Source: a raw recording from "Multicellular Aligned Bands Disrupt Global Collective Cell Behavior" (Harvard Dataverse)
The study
The authors confine primary pig aortic valve interstitial cells to circular collagen islands, nominally 400 µm across, microcontact-printed on polyacrylamide gels of about 20 kPa, and study how the cells organise and behave as a group. The archive also holds separate daily-imaging and calcium-depletion experiments; equal island numbers across experiments do not imply the same island.

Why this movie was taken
It is one of a set of time-lapses of untreated islands; it was not selected for what it shows and may be uneventful. One island is filmed. Grey is phase contrast; red, where present, is the authors' overlay, inferred to be propidium iodide (dead-cell nuclei), reportedly applied at the start. Red brightness is uncalibrated and changes across the whole experiment, so fading does not mean recovery or clearance. There are 50 frames, inferred to be 30 min apart (about 24.5 h), at roughly 1 µm per pixel; no clock or scale bar is given. Cell type is inferred from the paper, and culture age at the start is unknown. No stimulus is recorded. The crop follows the island; black margins lie outside the camera field and may move and hide part of it. Abrupt whole-frame focus or shading changes are artefacts. Grey was divided by each frame's median and shown at one fixed contrast, with red overlaid again at fixed gain.

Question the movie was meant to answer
How do the arrangement, shape and movement of cells in a confined island change, if at all, over about a day, and where do red-marked nuclei appear?

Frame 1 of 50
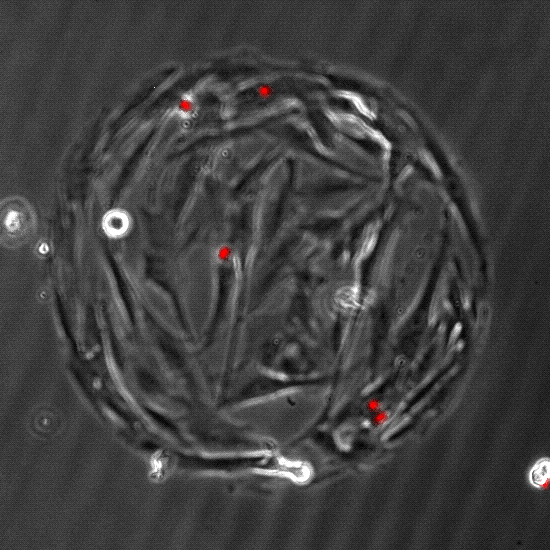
Valve interstitial cells are the fibroblast-like cells that maintain the aortic valve's collagen matrix, and they can become contractile myofibroblasts. Here they adhere to a collagen disc on a gel of about 20 kPa. In other work, such cells pull on their matrix through actomyosin and integrin adhesions and on neighbours through cadherin junctions. Because the surrounding gel offers little to grip, the group should behave as one tensed sheet whose edge cells are anchored inward but not outward. The movie asks whether that arrangement holds, flows or breaks over a day without any added stimulus.

The island starts as a nearly confluent, already organised sheet. Rim cells are thin and bend along the boundary, as expected when an edge guides spreading, whereas interior cells are broader and, despite some scatter, mostly share one steep axis across the disc. A smooth area near the lower rim, bounded by a curved edge, is either a very flat cell or uncovered substrate; one frame cannot tell. At that rim, a strongly refractile, elongated cell with a rounded end is probably thick or weakly attached. Propidium iodide marks five nuclei on the island, four toward the periphery and one inside, so a few cells had probably lost membrane integrity by the start.

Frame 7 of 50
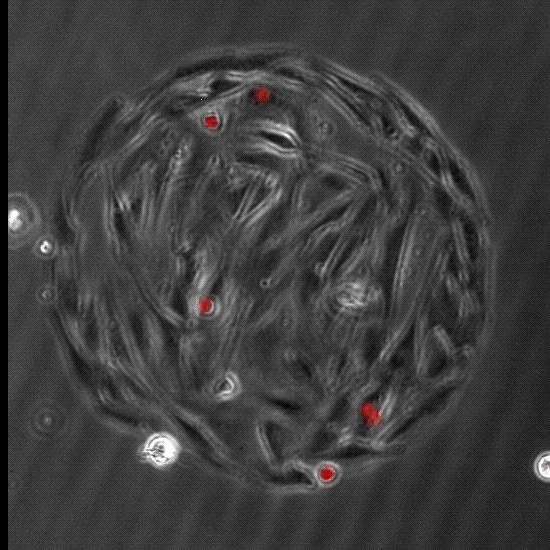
The sheet is proliferating and rearranging inside an outline that hardly changes. In the lower interior, a spindle-shaped cell rounds up, then separates into two bodies that flatten back into the sheet over about 1.5 h. This is the sequence of mitosis, in which cortical tension rounds the cell before its daughters re-adhere. Bright doublets at the upper-right rim and in the left interior also flatten within a frame or two, so they are probably further divisions. The refractile rim cell noted earlier also respread, so it was probably dividing or remodelling rather than failing. The smooth lower area is now occupied by cells, and interior cells look narrower and more closely packed.

The interior propidium iodide-marked nucleus travels roughly 55 µm while debris off the island stays put, so neighbours are probably carrying this dead material. The upper-left marked nucleus sits for one frame within the outline of a large refractile sphere that flattens within an hour, while the compact mark persists. A living cell that rounded beside or around the corpse explains this better than the dead cell itself changing shape. A sixth marked nucleus, in a round body, appears at the lower rim: a new death or a displaced corpse. Nearby, another rim cell has just rounded, trailing fibres, and could be dividing or detaching.

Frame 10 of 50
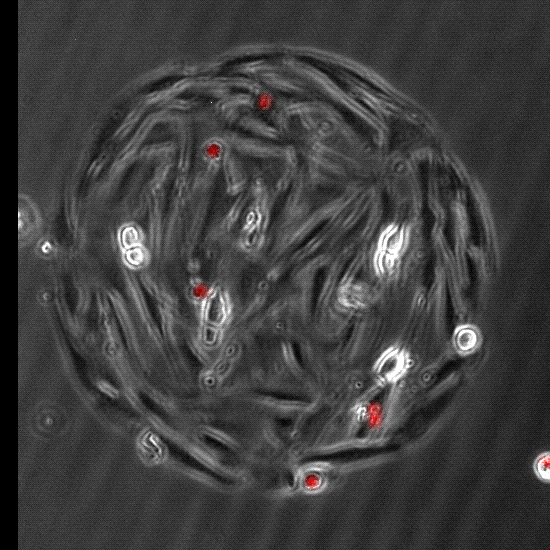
The island is in a burst of division. The lower-left rim cell that was rounded in the last note splits into two bodies and flattens within an hour, so it was dividing, not detaching. Two more refractile pairs form and respread under the upper rim. Cells at left, centre and right of the interior then round up and become paired, while fresh refractile cells appear at the right rim, to the lower right and beside the interior dead nucleus. The last group could be entering mitosis or, less likely, detaching. Several daughter pairs lie along their neighbours' long axis, as expected if stretched cells orient the spindle. The clustering may reflect partial synchrony, perhaps after a medium change, but this is a guess.

The outline barely changes, so new cells probably add to crowding. Propidium iodide marks no clear new death on the island. The upper-left marked nucleus shifts inward by roughly 25 µm, supporting passive transport by moving neighbours.

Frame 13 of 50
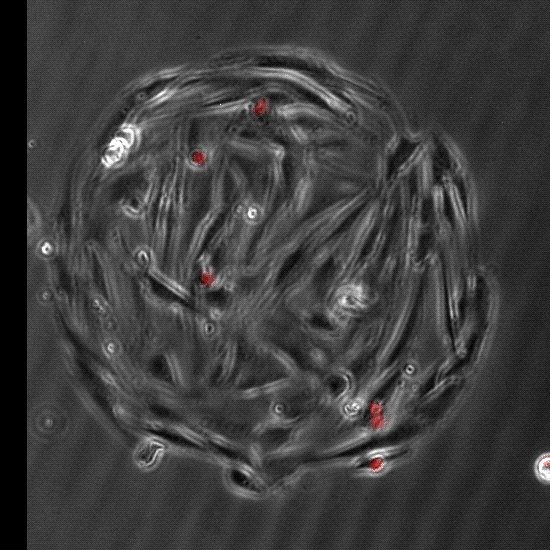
The sheet's edge is beginning to give way, so the stable outline of earlier notes no longer holds. The upper-right rim draws inward and notches where long, straight cells converge from the interior. Rim cells just below recede, leaving a step on the right, and the lower edge straightens beside a projecting cell. Actomyosin tension along these aligned cells is probably pulling the rim away from weak anchorage; rim cells crawling inward could also do this.

The division burst subsides. The refractile cells at the right rim, to the lower right and beside the interior dead nucleus all flatten into the sheet, favouring mitosis over detachment, though not every split is resolved. A new pair rounds at the upper-left rim.

The lower-rim propidium iodide-marked nucleus travels steadily about 60 µm along the edge, now within a spindle-shaped outline. A live rim cell probably carries or has engulfed it. No clear new death appears, even near the notch.

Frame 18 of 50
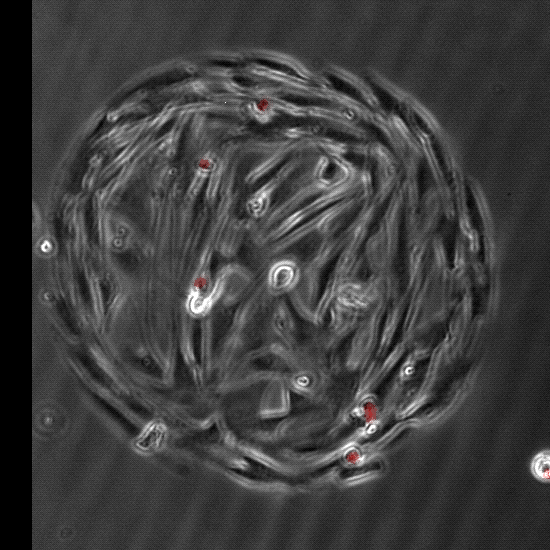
The sheet has repaired its edge, so my earlier reading that the rim was giving way was too strong: the retraction was transient. Rim cells close the upper-right notch within about 2 h, smoothing the right-hand step and lower edge too. Under the upper rim, cells now form a thicker circumferential band, while interior cells stay in straight bundles, many still converging toward the former notch. Probably rim cells respread and slid over collagen that remained adhesive.

Division continues. One cell at the notch and one in the upper interior round up together, split within a frame and flatten, so new daughters may have helped fill the gap. A central cell has just rounded. By contrast, the cell beside the interior dead nucleus contracts from a spindle and stays refractile and lumpy for about 1.5 h, suggesting slow respreading or blebbing, without propidium iodide marking.

The lower-rim marked nucleus advances roughly 45 µm farther along the edge in the first hour or so. It then reverses by about 65 µm within an hour, to behind where it stood when the notch opened, as if carried by a rim cell moving both ways.

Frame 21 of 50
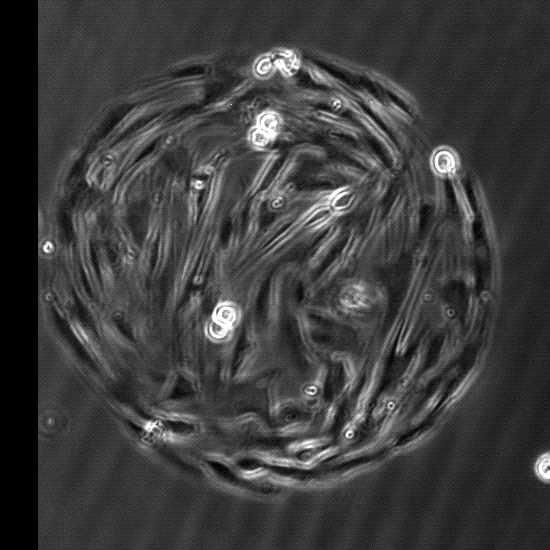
Division picks up again, in the interior and at the rim. The rounded central cell splits into two small bodies and merges back into the sheet within about an hour, and the upper-right interior cell becomes a pair, then re-extends toward neighbouring bundles. Two tight daughter pairs then appear abruptly, one beneath the upper rim and one mid-interior, while a third, lumpier pair forms on the top rim, aligned along the edge.

A right-rim cell rounds while still tethered by a thin fibre, and the outline notches beside it. Mitotic rounding of one edge cell probably opens such gaps temporarily; the lower rim also breaks into a step and reseals within about an hour. This offers another explanation for the earlier notch besides bundle tension. The lumpy interior cell respread, arguing against death.

Propidium iodide fades everywhere, even in the off-island body that remains in place. This is loss of readout, not clearance, so new deaths can no longer be excluded.

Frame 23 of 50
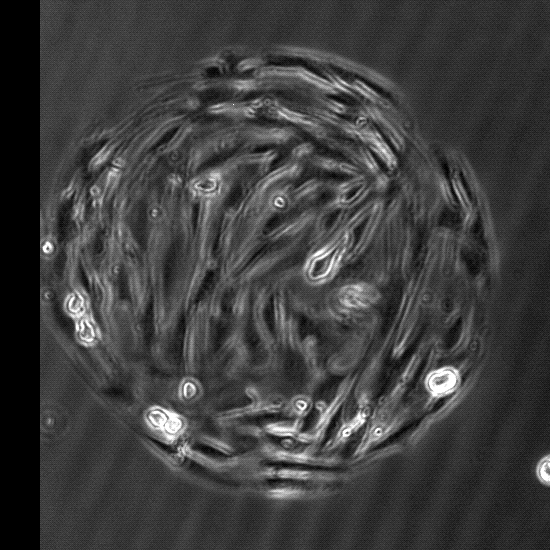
Division shifts back toward the rim. The tethered right-rim cell splits into two bodies, then flattens within about half an hour, confirming mitosis. On the left rim and just inside the lower-left rim, cells round up and become pairs by the next frame, the left pair lying along the edge as if rim tension or shape oriented the spindle. The three earlier pairs have already respread. A lower-right spindle-shaped cell has rounded and a central one has drawn up into a teardrop; both may be entering mitosis. A lumpy upper-left interior cell is already less refractile, suggesting daughters respreading rather than death.

The upper-right indentation outlasts its rim cell's division, with interior bundles still converging just inside it. This weakens my suggestion that mitotic rounding alone opens such gaps; sustained actomyosin tension probably contributes, though the daughters have had little time to spread. Propidium iodide remains unreadable, so new deaths cannot be excluded.

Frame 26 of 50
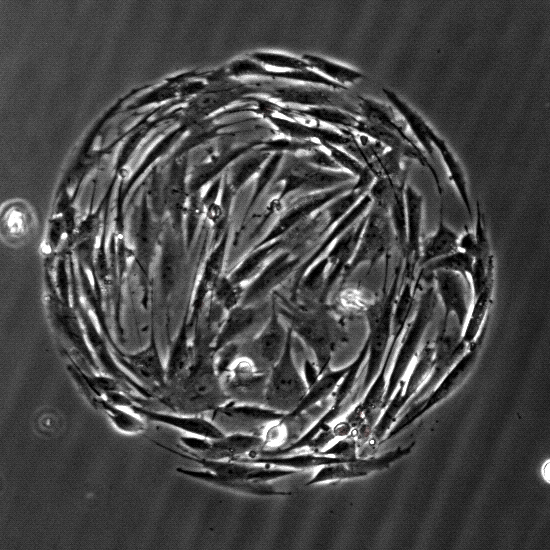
Division continues while the sheet reseals its edge again. The two left-hand daughter pairs flatten into the rim within one frame. The central teardrop rounds fully, then disappears into the sheet, fitting mitosis although its split falls between frames. The lower-right cell becomes two bodies and lengthens along its neighbours as it respreads. Fresh rounded cells appear in the lower interior; one, still refractile in the latest two frames, may be in mitosis or detaching.

The upper-right indentation largely closes within about an hour, and a long spindle cell now lines that edge. Interior bundles still converge just inside, so my last note gave sustained tension too much weight: respreading daughters or sliding rim cells can evidently restore the edge despite any such pull.

Sharper focus shows thin cells wrapping the rim, straight interior bundles and broad, flat cells low in the interior; this contrast is not new remodelling. Smooth patches between cells remain either bare collagen or very flat cells. The propidium iodide signal is faintly readable again, at six places on the island: one under the upper rim, two in the left half of the interior and three near the lower-right rim. Six nuclei were marked before the signal faded, so these are probably the same corpses and no new death shows.

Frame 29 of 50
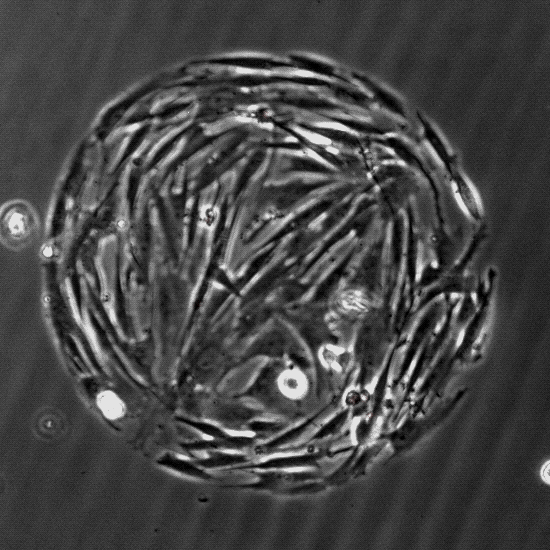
Division continues in the lower interior and at the rim, while the right-hand edge reopens. Both rounded cells from the last note flatten into the sheet, one within a frame and the other, nearer the rim, over about 1.5 h; this favours mitosis over detachment. One interior cell then rounds and becomes a paired or lobed body. Beside it, a spindle with bright, retracting edges becomes a smooth sphere in one frame, as expected when cortical tension rises and adhesions loosen at mitotic entry. A lower-left rim cell also rounds, then elongates along the edge; it has probably started to divide.

On the right rim, a cell shortens, turns refractile and shifts upward, leaving a notch beside it; tension or rounding could each contribute. A step opens farther down too. The round, propidium iodide-marked body at the lower right moves inward by roughly 35 µm in 1.5 h, probably carried by neighbours. It is one of the six faint marks already present, and no further nucleus becomes marked.

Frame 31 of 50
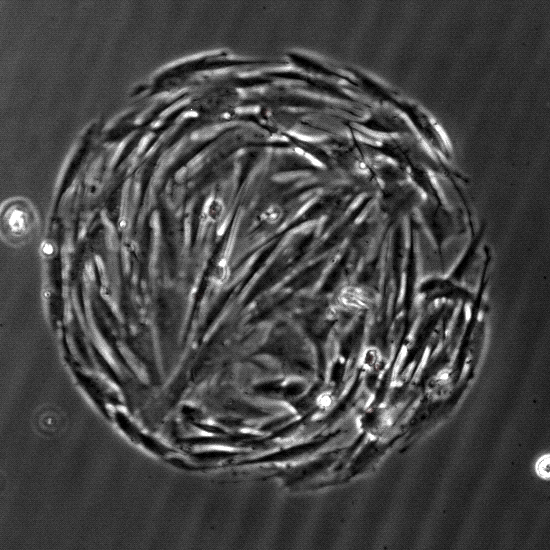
The sheet keeps dividing while gaps in its rim move around. The lobed interior cell lengthens and flattens among its neighbours within one frame, consistent with daughters respreading, and the bright lower-left rim cell flattens just as quickly. The neighbouring sphere first becomes small and irregular. Next, spread cells occupy its place, with a smaller refractile body about 30 µm away, toward the lower rim. Mitosis with one daughter still round is likely, but no clean split is visible, so blebbing or partial detachment remains possible.

Rim cells form a smoother lower-left band and close the lower right-hand step. Yet cell ends part at the upper-left and top rim, and a thin strand borders the persistent right-hand gap. Probably cells slide and pull along the boundary, so closure in one place can accompany opening elsewhere. Two faintly propidium iodide-marked bodies at lower right move about 30–45 µm in an hour, mostly along the lie of the elongated cells there and only partly inward, supporting passive transport by those cells.

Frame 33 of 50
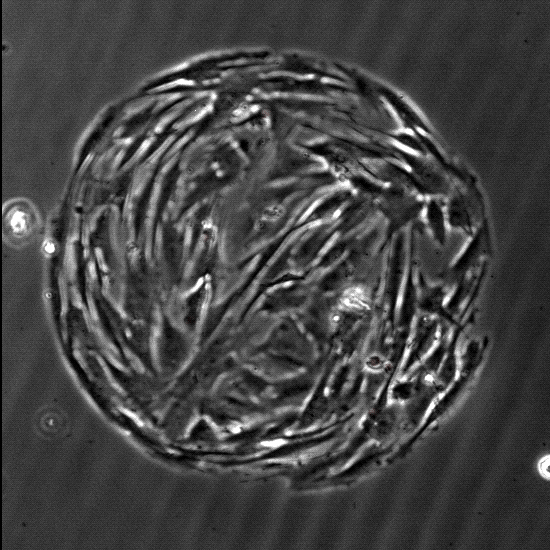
The sheet spends this hour respreading and closing its rim, with little clear mitotic rounding. The small sphere left from the uncertain split slides toward the lower rim, then is lost among elongated cells there by the next frame. Rapid re-adhesion supports a late daughter over detachment, though the split was never seen.

At the top, rim cells extend along the boundary until their ends nearly meet, and the upper-left step fills in. On the right, cells round the outer edge of the notch, but smooth, cell-poor ground stays enclosed behind them as the arched cell below contracts into a smaller, branched shape. A new step opens farther down. This fits rim cells bridging a gap before the interior refills it, with tension probably redistributed along the edge.

In the upper interior, long cells also draw apart, widening a smooth patch. The nearby propidium iodide-marked body drifts about 25 µm downward, and a second one in the left interior moves just as far the same way, so neighbours are probably carrying both. The same six marks remain, with no sign of a new one.

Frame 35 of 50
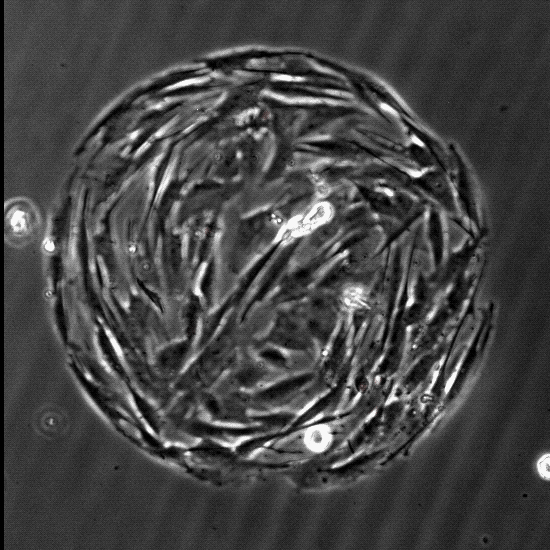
Mitotic rounding resumes after the quiet hour. In the upper interior, a spindle in the diagonal bundle swells and brightens, then becomes a lobed body half an hour later, with one rounded end and a tapered end still joined to the bundle. It is probably dividing along its neighbours' axis, but no clean split shows, so uneven retraction or blebbing remains possible. Near the lower rim, a plump spindle becomes a smooth sphere in one frame, consistent with cortical contraction at mitotic entry; early detachment would look similar.

The right-hand gap now fills from within. Elongated cells occupy much of the enclosed smooth ground, leaving a small triangle bordered by thin strands. This supports the bridge-then-refill sequence, although the step farther down stays open. The top seam seals, and a thin, granular margin spreads outward at the lower rim, so that collagen probably remains adhesive.

The faint propidium iodide-marked body at lower right reverses, slipping roughly 30 µm back along the elongated cells it had moved up, which again suggests a passive load on cells that move both ways. No additional nucleus is marked.

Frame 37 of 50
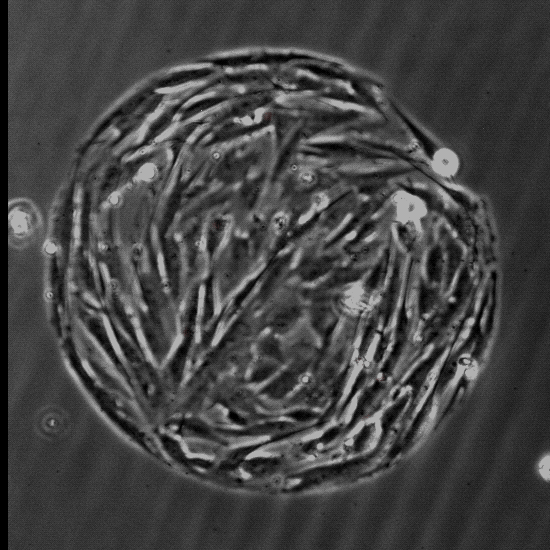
The sheet completes two mitoses and starts another round while sealing part of its edge. The sphere near the lower rim becomes a two-lobed pair within half an hour, then flattens among neighbours by the next frame; this favours division over detachment. The lobed upper-interior body is absorbed into its diagonal bundle just as fast, so respreading daughters now seem likelier than blebbing. A right-interior cell goes from a small refractile body to a large round one with short attached processes, and a smooth sphere appears on the upper-right rim. Both are probably entering mitosis, although early detachment remains possible.

Beside the rim sphere, the edge pulls into a flattened notch, while cells close the step farther down and smooth the lower rim. This again fits rounding or tension opening one place as rim cells spread elsewhere. At lower right, a ring-like body without propidium iodide signal travels roughly 55 µm along the rim within the hour, probably carried by cells. The lumpy right-central body stays put, unlike mitotic cells, so it is probably debris or a lasting clump.

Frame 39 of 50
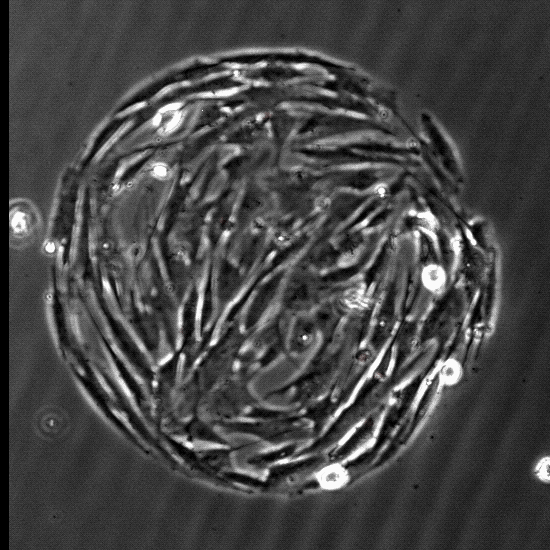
The sheet starts another cluster of cell rounding, while the upper-right rim sphere settles back onto the island. That sphere shrinks to a small refractile body joined to a bright strand, and by the next frame elongated, flat cells lie there. Re-adhesion argues against detachment and fits mitosis, though no split was seen. The edge now bulges outward around them, with indentations above and below, so they have filled the notch only partly.

The right-interior cell stays rounded and lumpy for half an hour, then gives way to curved, elongated bodies, probably respreading daughters. Just below, a bright-edged spindle is replaced by a smooth sphere in one frame, probably by cortical contraction at mitotic entry, although a displaced round cell is possible. Spheres also appear at the lower-right and lower rims, and a lobed body in the upper-left interior; these may be dividing or loosening. Interior bundles keep their orientation throughout, so local rounding does not dissolve the larger pattern.

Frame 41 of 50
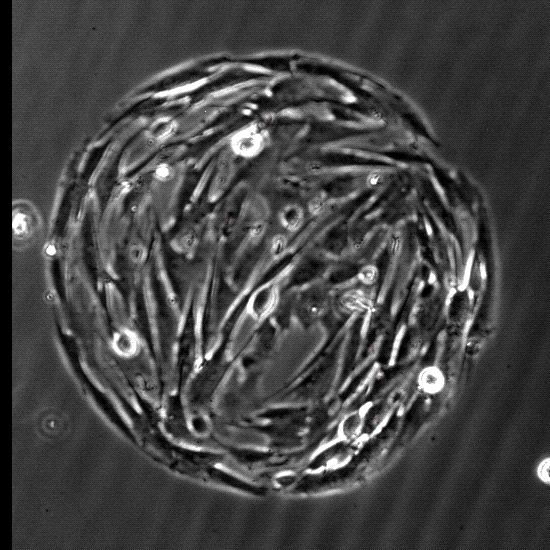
The sheet finishes one round of cell rounding and begins another, while contact between cells loosens in the lower interior. The lower-rim sphere is replaced by elongated, refractile cells within half an hour. The right-interior sphere gives way to small bodies with short attached processes, and the upper-left lobed cell flattens more slowly. All three favour mitosis and re-adhesion over detachment, although no clean split shows. The lower-right rim sphere differs: it becomes an irregular mass with radiating fibres, then a smooth sphere lies just inside. The same cell may have re-rounded, or a neighbour may have entered mitosis.

New spheres appear in the upper and lower-left interior, and spindles in the central diagonal bundle and near the lower-right rim swell while still tethered, probably as cortical tension rises.

Rim cells fill the lower indentation at upper right, leaving a step above. In the lower interior, a smooth patch widens beneath a newly jagged cell margin, probably a retracting edge. Its middle is as featureless as the bare gel outside the island, so it is probably uncovered collagen, though a very flat cell cannot be ruled out. Propidium iodide still faintly marks the same six nuclei, none of them new.

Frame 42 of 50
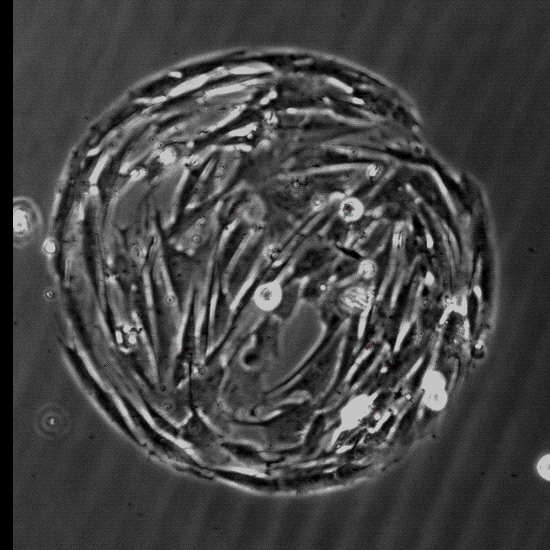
The sheet carries its latest round of mitosis forward, with cells at successive stages. The sphere at the lower-right rim becomes two touching lobes aligned with the neighbouring edge, so it was most likely a dividing cell, which weakens the loosening reading. The swollen spindle in the central bundle becomes a sphere still drawn to a point along the bundle, as expected if cortical tension rounds the cell while retraction fibres hold its place. The tethered cell near the lower-right rim also thickens, and a new sphere appears in the right interior. Meanwhile the upper-interior sphere gives way to elongated bodies, and the lower-left one to a cluster of small bodies; both are probably daughters respreading, though blebbing could explain the second.

At upper right, the rim cell's tip retreats roughly 30 µm along the boundary, widening the notch, while the lower rim smooths over. The lower-interior patch narrows but extends upward, with a cleaner margin, suggesting that its borders are shifting under tension rather than simply opening. The six propidium iodide marks persist; an even fainter speck over the right-interior sphere, seen in this frame only, is too weak to call a death.

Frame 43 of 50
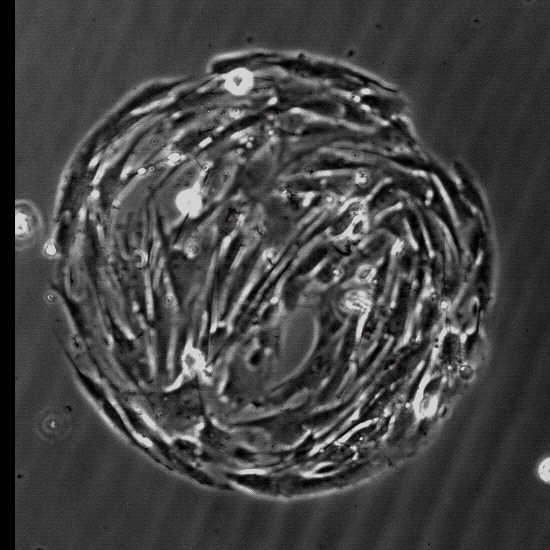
The sheet absorbs most of its last round of rounded cells within half an hour while another round begins. The tapered central sphere is replaced by long cells lying along the same bundle, so its daughters probably re-extended along tracks kept by retraction fibres and neighbours, though the split fell between frames. The two-lobed rim cell at lower right becomes an elongated, tethered body, and the thick cell beside it gives way to thin spindles. The right-interior sphere is now an irregular body with attached processes, and the lower-left cluster has flattened, favouring respreading over blebbing.

New spheres appear at the top rim and in the upper-left interior, the latter still tethered, and a lower-left cell contracts into a star shape. Beside the top sphere the rim splits into a step, again consistent with rounding loosening edge contacts. The upper-right notch also widens as the rim cell's tip retreats further, but there without an adjacent sphere, so tension or migration probably contributes. The lower-interior patch shrinks slightly as cells move over its upper end.

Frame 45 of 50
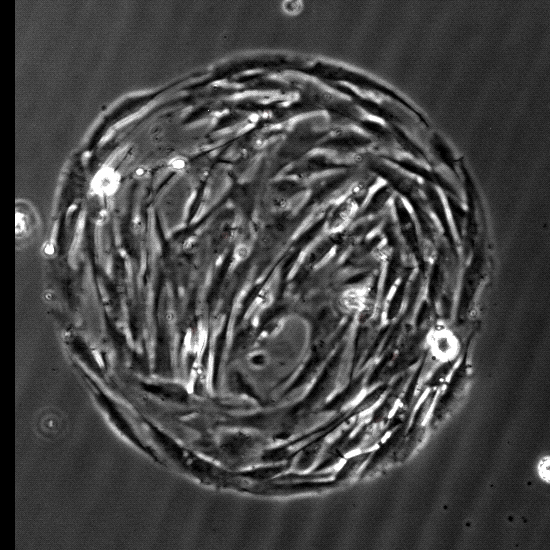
The sheet finishes three probable mitoses and seals both upper gaps. The top-rim sphere divides into two lobes along the edge within half an hour; by the next frame they have flattened and the step beside them has closed. Over the whole hour, cells on both lips of the upper-right notch extend along the boundary until only a thin seam remains, the upper tip advancing roughly 45 µm and the lower lip somewhat less. Rim gaps thus still reseal quickly, probably because the collagen stays adhesive and cells slide along the edge.

The tethered upper-left sphere becomes a tapered pair of elongated bodies, then flattens. The star-shaped lower-left cell becomes a refractile oval, then narrow parallel spindles along its bundle, fitting mitotic rounding and respreading, though its split is unseen. Near the right rim, another oval rounds into a sphere, and a new sphere appears at upper left; both may be entering mitosis.

The lower-interior patch widens again as its left border recedes, so the previous shrinkage was temporary. Propidium iodide marks no lasting new nucleus.

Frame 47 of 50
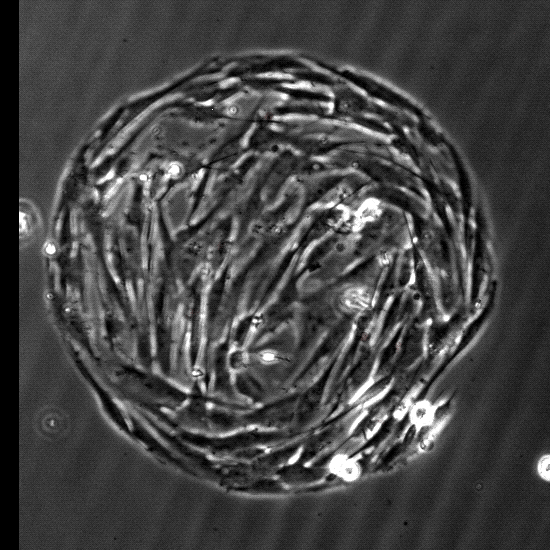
The sheet carries another mitotic round forward while its lower-right edge pulls open. The upper-left sphere lengthens into an oval, then thin cells replace it, fitting division and respreading. The right-rim sphere stays tethered for half an hour, then gives way to elongated cells. Two new spheres, in the upper-right interior and at the lower rim, become a lobed cluster and a touching pair; the pair is the clearer division. Another sphere with short processes appears at lower right, probably newly rounded, though a displaced cell is possible.

Beside that sphere, the margin retreats roughly 30–40 µm within half an hour. Long cells now span the notch as a straight, inward-slanting edge, suggesting tension between remaining anchors, with rounding probably loosening contacts. The upper-right seam seals.

In the lower interior, a small refractile body and fine processes cross the smooth patch, so cells may be recolonising it. Cells thin out farther up, leaving new smooth ground below the lobed cluster. The same six propidium iodide marks persist, with no new one beside the notch.

